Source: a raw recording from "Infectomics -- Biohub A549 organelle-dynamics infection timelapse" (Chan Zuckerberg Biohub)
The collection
Live A549 human lung adenocarcinoma cells carrying fluorescent reporters were filmed in 3D on Mantis, a combined label-free and light-sheet microscope. With this marker there are 45 fields with dengue virus (MOI 5; five wells) and 9 uninfected control fields (one well). Fields of one well can overlap, so they are not independent replicates. The movie was not chosen for what it shows and may be uneventful.
This movie: dengue virus, MOI 5. Left, fluorescence: green is SEC61B (endoplasmic reticulum), magenta is pAL40 (viral infection reporter). The record does not describe how pAL40 works; from general knowledge, flavivirus sensors of this kind are anchored in the endoplasmic reticulum and move into the nucleus once the viral protease cuts them. Right, label-free phase of the same field, one plane. There are 67 frames, 30 min apart, from 3 to 36 h after infection (taking the archive's 'hours post perturbation' as the first frame); 0.227 µm per pixel. Fluorescence is a projection that may not span the cells' whole depth, shown with gamma 0.7 and fixed contrast; the brightest parts can saturate. Bleaching, drift and focus are uncorrected. Machine-predicted channels are not shown.

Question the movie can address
Do the infection reporter, the endoplasmic reticulum marker and the cells' shape or number change over the recording, and if so when and in which cells?

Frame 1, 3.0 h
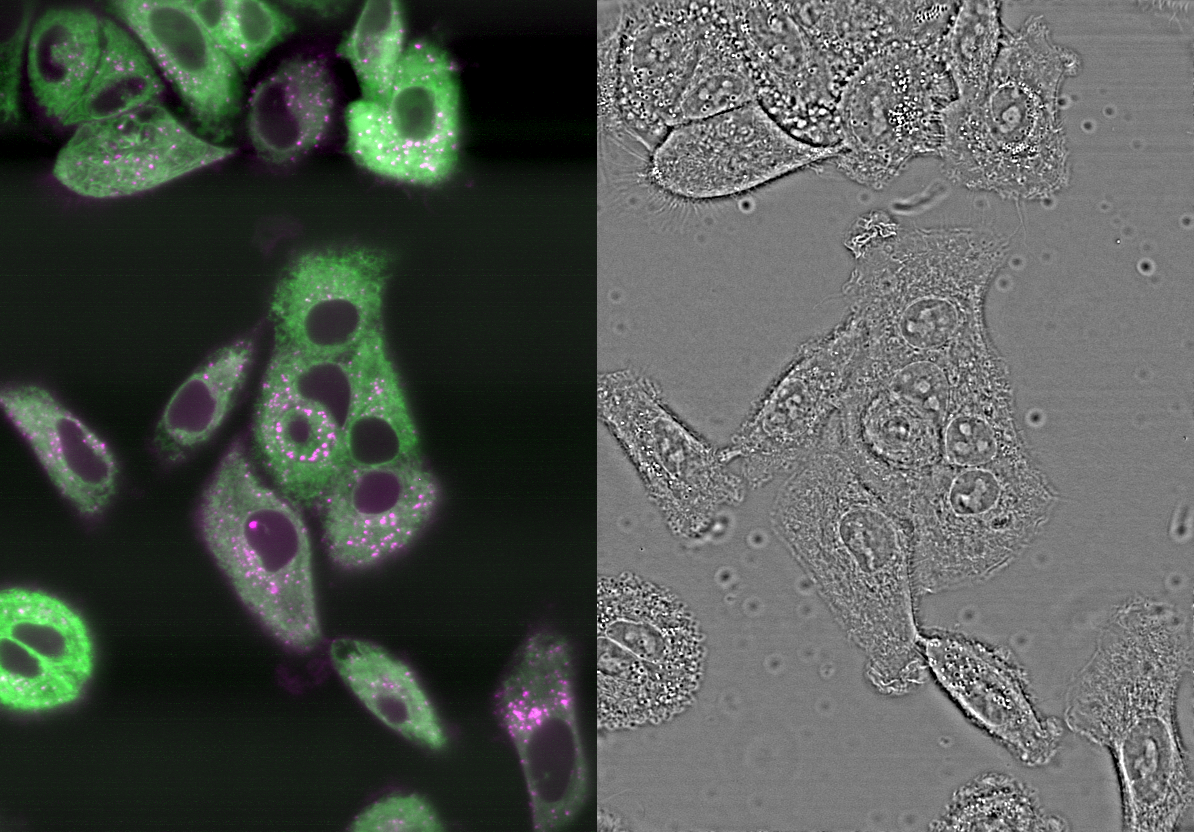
These A549 cells are lung epithelial cells whose endoplasmic reticulum (ER), marked by the translocon subunit SEC61B, runs from the nuclear envelope to the cell edge. Dengue depends on this organelle: its RNA genome is translated there into one polyprotein, which host and viral proteases cut, and its replication complexes form in remodelled ER membrane. If pAL40 works like a published dengue sensor (PMC9640912), it stays on the ER until the viral protease frees it to enter the nucleus, so the movie asks which cells make that switch, when, and whether their ER and shape then change.

At 3 h, most cells look unperturbed. They are spread and attached, with clear nucleoli in phase and a lacy ER at thin margins. One cell in the upper cluster is probably in mitosis: it has drawn back on retraction fibres, has no nuclear outline, and its ER runs around cleared gaps. SEC61B level varies between cells, probably through uneven expression and thickness. pAL40 sits in the ER region and in puncta, and nuclei show only a faint haze, so no nucleus is convincingly reporter-positive. The puncta are probably reporter in lysosomes or aggregates rather than viral replication sites, since little viral protein is expected this early. In the central group, a round cell ringed by puncta indents a neighbour's nucleus into a crescent, as the outer nucleus does in entosis (PMC10907354), suggesting one cell lies inside another. A rounded body at the field's edge holds two nuclei, either in one cell or in two tightly pressed cells.

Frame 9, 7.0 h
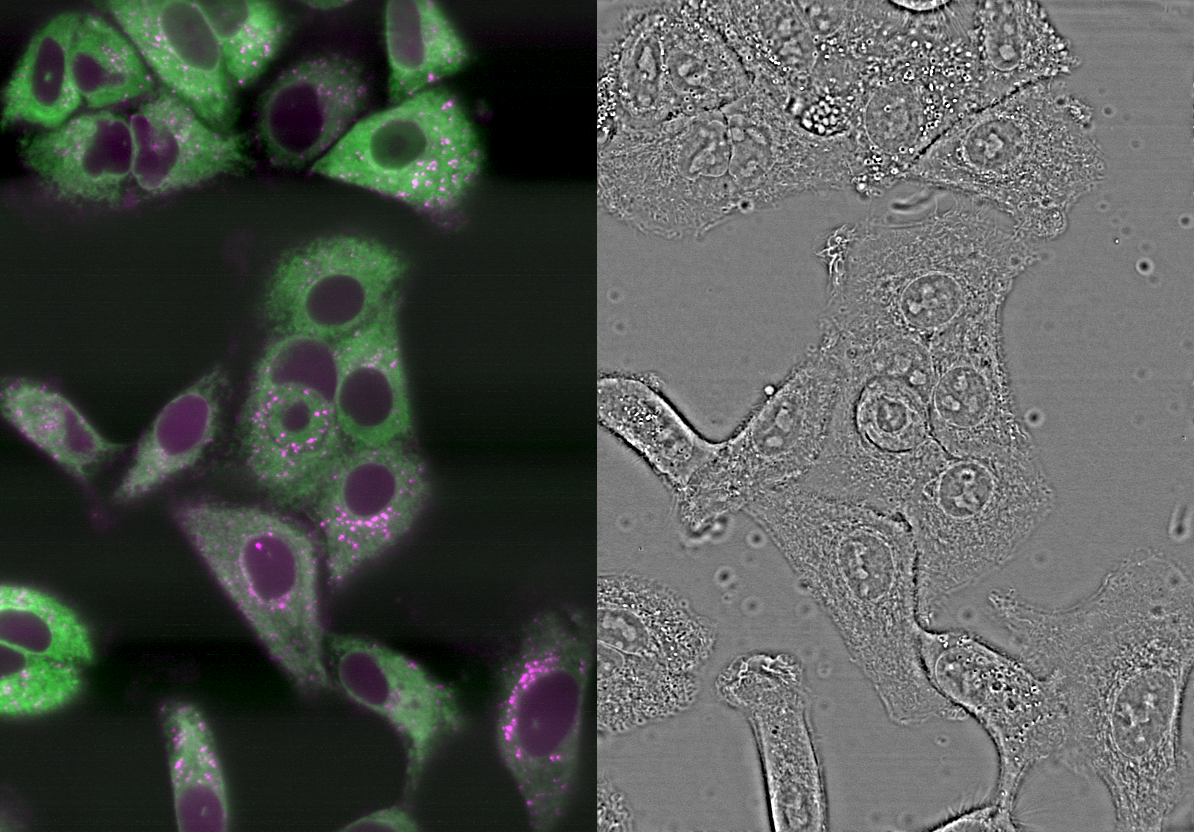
At least one cell in the upper cluster completes division after virus exposure. The mitotic cell seen at 3 h has become two compact daughters by 3.5 h. At 4 h they are spread apart, each with its own nucleus and ER, and they then press together as their nuclei enlarge. At 7 h the two lobed nuclei lie side by side with ER between them.

pAL40 rises gradually in the nucleus of the slender cell left of the central group, most clearly from about 5.5 h. Its nuclear signal is only about 0.6 of the level in its cytoplasm at 3 h but roughly equal to it by 6 to 7 h. This could be the first sensor release by viral protease, but it is early and modest, and other nuclei also brighten slightly, so changing cell thickness or reporter expression could contribute. Puncta persist elsewhere, and in the large cell at lower right they gather beside the nucleus, perhaps as lysosomes moving inward. The ER shows no clear collapse, and the apparent engulfed cell keeps its nucleus.

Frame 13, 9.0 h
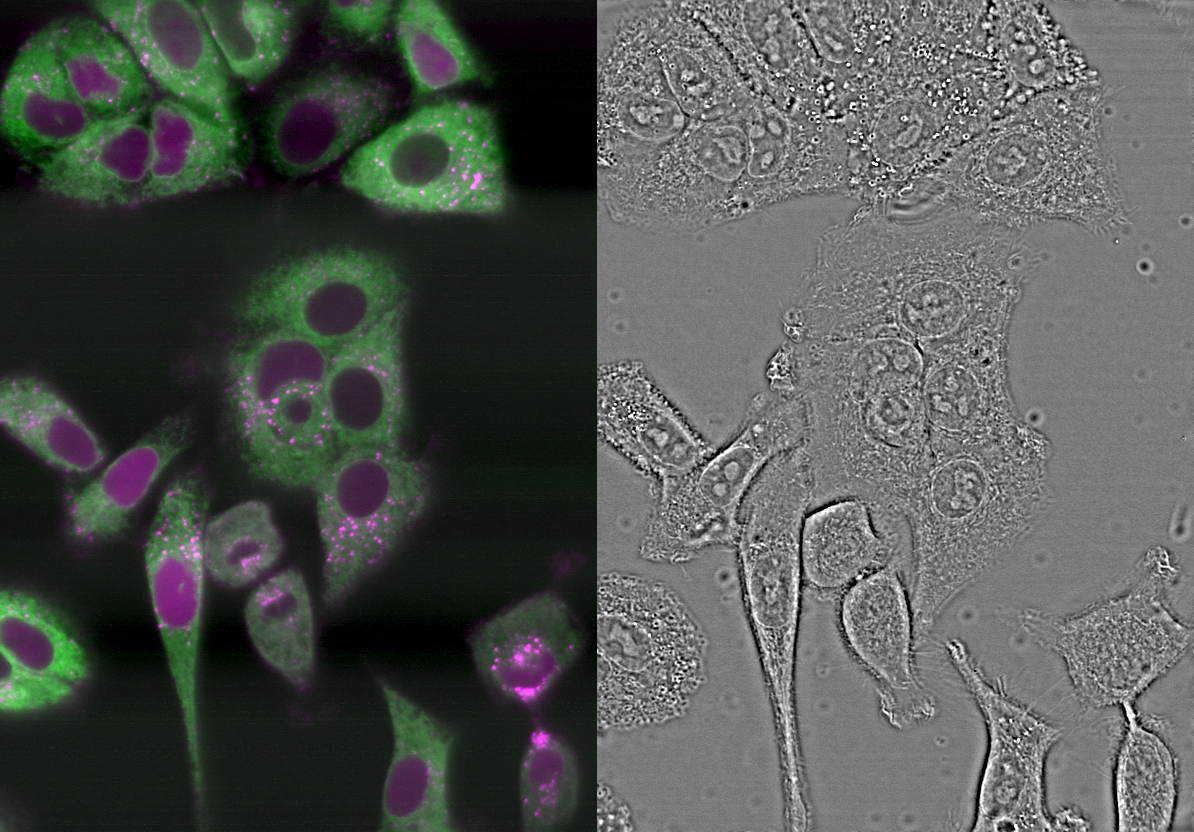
Two more cells complete mitosis, so early virus exposure has not stopped division here, although neither cell is shown to be infected. The cell below the central group and the large cell at lower right still have intact nuclei at 8.0 h. By 8.5 h both have retracted, with chromosomes aligned at metaphase and SEC61B-marked ER excluded from the spindle region. By 9.0 h each has become two daughters, and the lower-right pair is still joined by a thin bridge. Envelope breakdown mixes the faint nuclear pAL40 haze into the cytoplasm. Its bright bands and puncta beside the daughters' chromatin are therefore not evidence of protease cleavage; they may be vesicles gathered there by late-mitotic microtubules.

Nuclear pAL40 keeps rising in the slender cell, and now also in the elongated cell that migrated upward beside it. Several upper-cluster nuclei brighten too, while most central nuclei stay dim. This uneven rise fits asynchronous sensor release, but rounder, thicker cells could contribute. Interphase ER shows no clear collapse.

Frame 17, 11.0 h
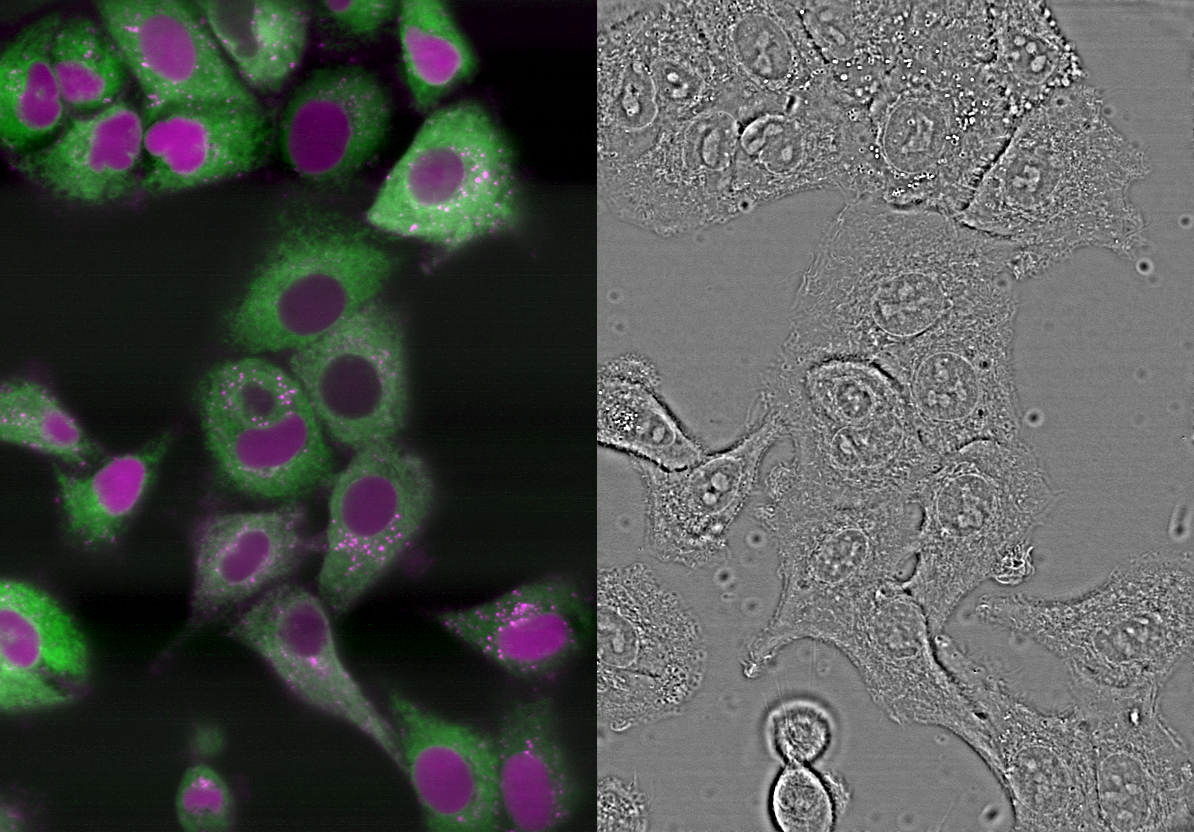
The elongated cell that migrated up beside the slender cell now divides. It is still stretched out with an intact, bright nucleus at 10.0 h. By 10.5 h it is rounded on a trailing fibre without a clear nucleus, and by 11.0 h phase shows two round, touching daughters. If its earlier nuclear rise was viral cleavage, that did not block mitosis, but growth and thickening before division could also have contributed. In fluorescence the upper daughter is faint, probably lying partly outside the imaged depth.

The slender cell, whose nuclear pAL40 rose earliest, stays in interphase, and its nucleus grows steadily brighter, to more than twice its level at 8 to 9 h while its cytoplasm does not. The earlier daughters rebuild their nuclei and respread, and pAL40 re-enters. The lower-right pair becomes bright, while the central pair stays moderate. Upper-cluster nuclei also brighten, especially the right one of the lobed pair, whereas the cell beside the apparent engulfed cell stays dim. This supports asynchronous release without proving it.

The host's crescent nucleus swings from above the engulfed cell to below it by 10.5 h. The inner cell keeps its own nucleus and ring of puncta, strengthening the cell-in-cell reading. Interphase ER still shows no collapse.

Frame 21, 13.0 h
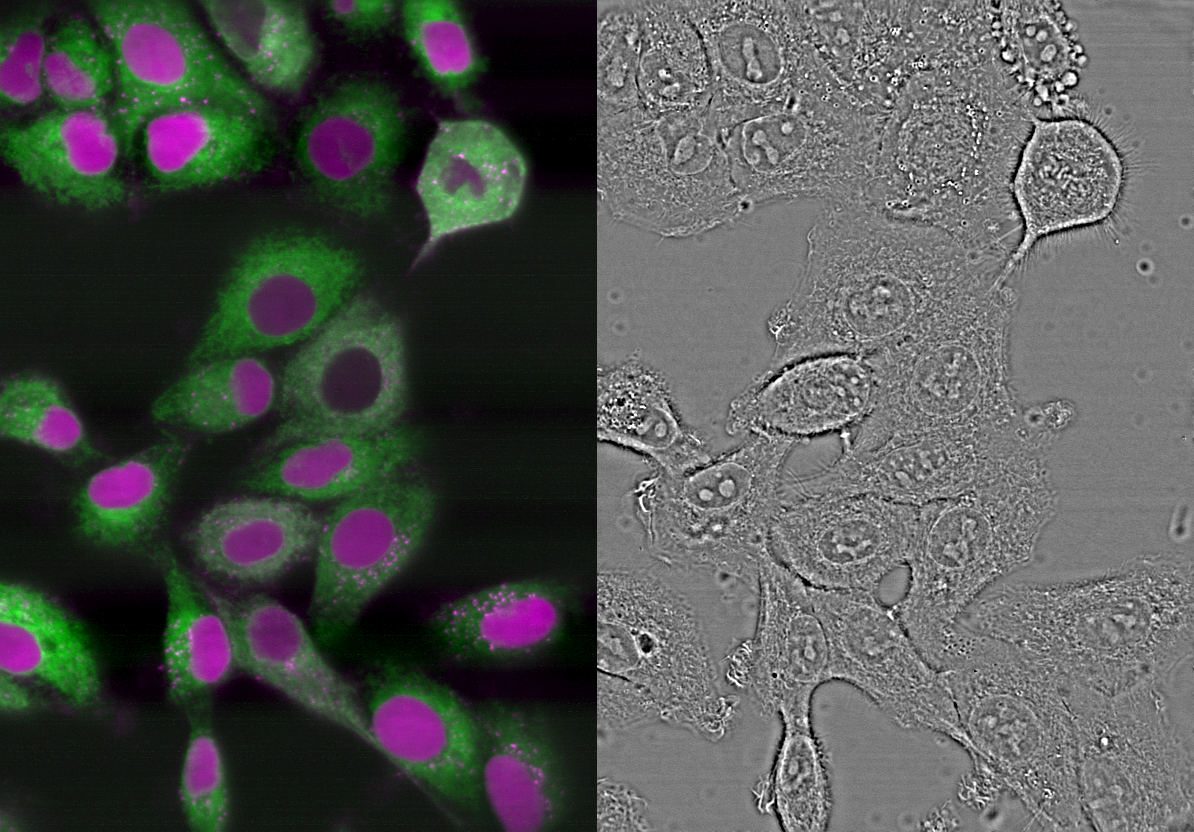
Mitosis continues, now in the host of the cell-in-cell pair. Host and inner cell round up together by 11.5 h around a single metaphase plate, with a pale cap at one end. By 12.0 h there are two daughters joined by a thin thread. In fluorescence each shows one nucleus, but by 13.0 h phase shows a second round body beside the upper daughter's nucleus. The inner cell has therefore probably survived its host's division and gone to one daughter, hidden for a while outside the imaged depth; a simple binucleate cell is less likely.

The migrating cell's daughters respread by 11.5 h and quickly regain bright nuclear pAL40. The large cell right of the upper cluster has an intact nucleus at 12.5 h, but by 13.0 h it has rounded on retraction fibres with an irregular chromosome region, probably prometaphase.

Nuclear pAL40 strengthens in the upper cluster, both lower-right cells and several central cells. The cell at the top of the central group holds little reporter, yet its nucleus now outshines its cytoplasm about threefold. Its central neighbour's nucleus stays dim in a reporter-rich cytoplasm. That contrast argues against a uniform imaging change and fits asynchronous viral cleavage. The interphase ER stays spread, without clear collapse.

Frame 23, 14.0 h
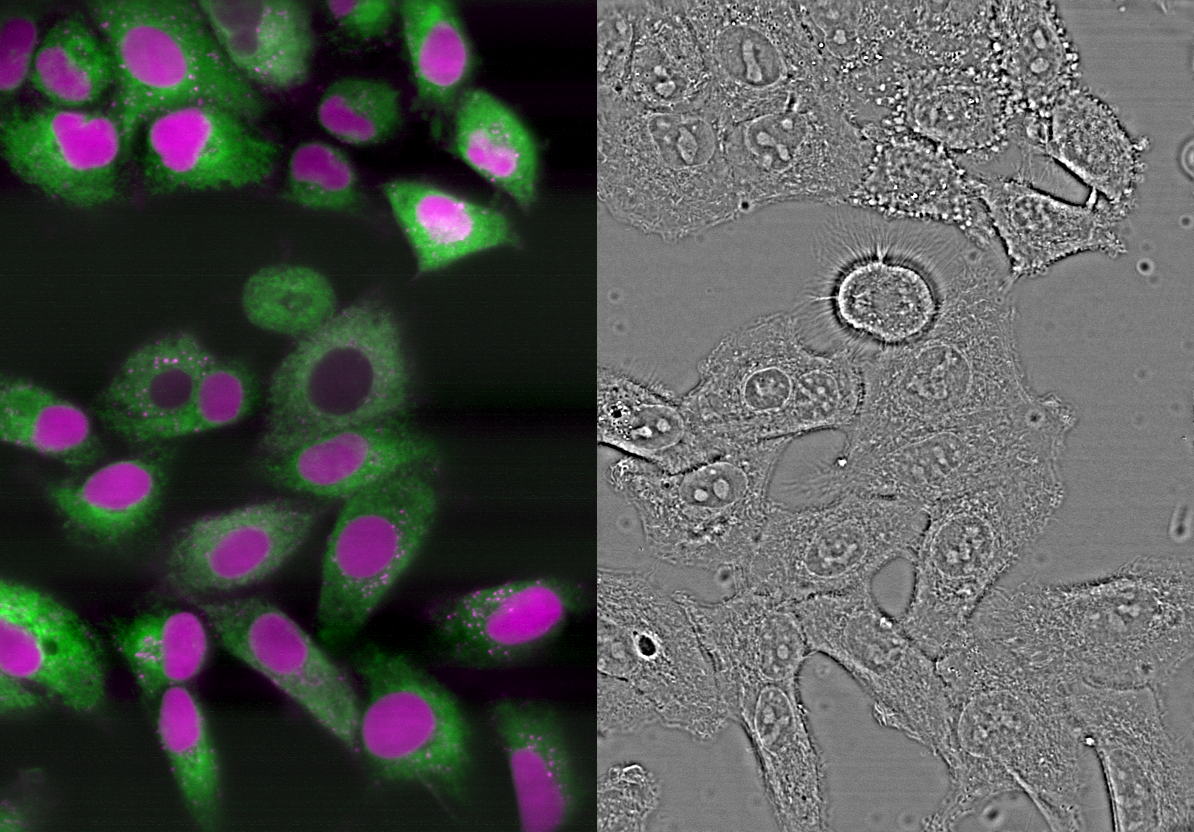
Mitosis continues in several cells, so infection has still not visibly arrested division. The prometaphase cell right of the upper cluster has two rounded daughters by 13.5 h, which respread with bright nuclear pAL40 by 14.0 h. Its dimmer neighbour, between it and the cluster, rounds up at 13.5 h and already has two daughters with re-formed, reporter-positive nuclei. The cell at the top of the central group loses distinct nucleoli at 13.5 h, then rounds with a central chromosome region free of most SEC61B.

Two cells in the lower central group gain nuclear pAL40 without dividing, fitting continued sensor release. Their dim-nucleus neighbour still has diffuse reporter in its cytoplasm, so lack of expression does not explain its dark nucleus; its sensor is probably still mostly uncut.

From 13.5 h, the puncta-ringed, dim nucleus is visible again, now beside the bright nucleus of the host's upper daughter and within the same outline in phase. The inner cell has thus outlived its host's mitosis. Its dim nucleus next to a bright one shows that the two do not share a cytoplasm, although a rounded cell lying on top of another would look similar. Interphase ER shows no clear collapse.

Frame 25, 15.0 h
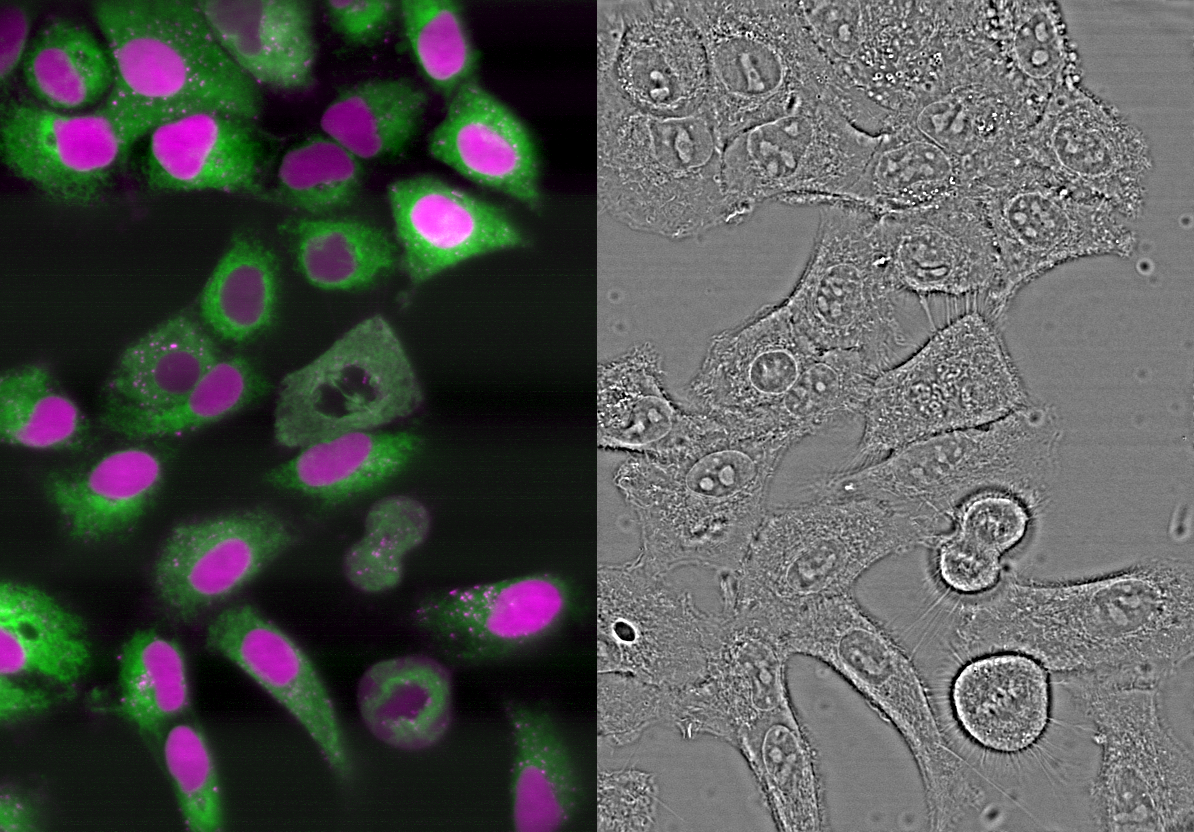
Three more cells enter or pass through mitosis, two of them with bright nuclear pAL40, so probable sensor cleavage still does not block division. The round cell between the groups makes two daughters joined by a bridge at 14.5 h, which respread with moderate nuclear pAL40. The reporter-bright cell at the right of the lower central group blurs its nucleoli at 14.5 h and is a pinched daughter pair by 15.0 h, its reporter dispersed.

The large reporter-bright cell below it reaches metaphase at 15.0 h. Its pAL40 fills the spindle region and the rim outside the SEC61B-marked ER, as expected for soluble, cut sensor released by envelope breakdown. The dim-nucleus neighbour also loses its nuclear outline, with ER strands crossing the cleared space while it is still flat, probably in prometaphase. There the ER-free gaps stay dark, consistent with mostly uncut, membrane-bound sensor, though chromosomes or low expression could contribute.

Interphase ER still shows no collapse.

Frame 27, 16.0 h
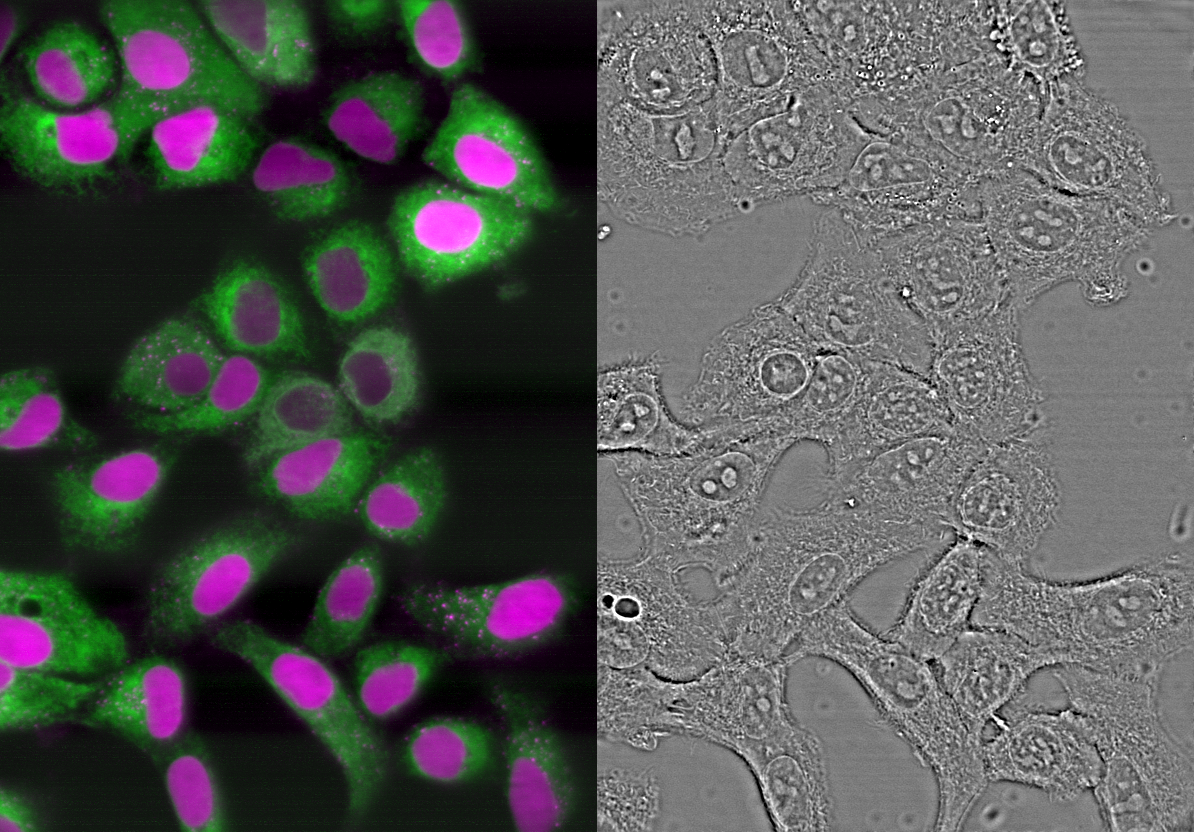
All three mitoses finish, and the six daughters make a useful natural comparison. The reporter-bright metaphase cell and the pinched pair each yield two separate daughters by 15.5 h, already with nuclear pAL40 that fills out as their nuclei enlarge and the cells respread by 16.0 h. This fits soluble, cut sensor being re-imported once the envelope re-forms. The dim-nucleus cell also divides by 15.5 h, confirming it was in mitosis, but its daughters rebuild small, dark nuclei that carry only a faint haze at 16.0 h despite reporter in their cytoplasm.

Envelope breakdown and reassembly therefore do not by themselves make a nucleus bright. This strengthens the view that the bright nuclei hold probably cleaved sensor, while these sisters inherited mostly uncut sensor, perhaps from an uninfected or slowly infected mother, though lower expression could contribute.

SEC61B-marked ER again surrounds every daughter nucleus, and neighbouring interphase cells show no clear ER collapse.

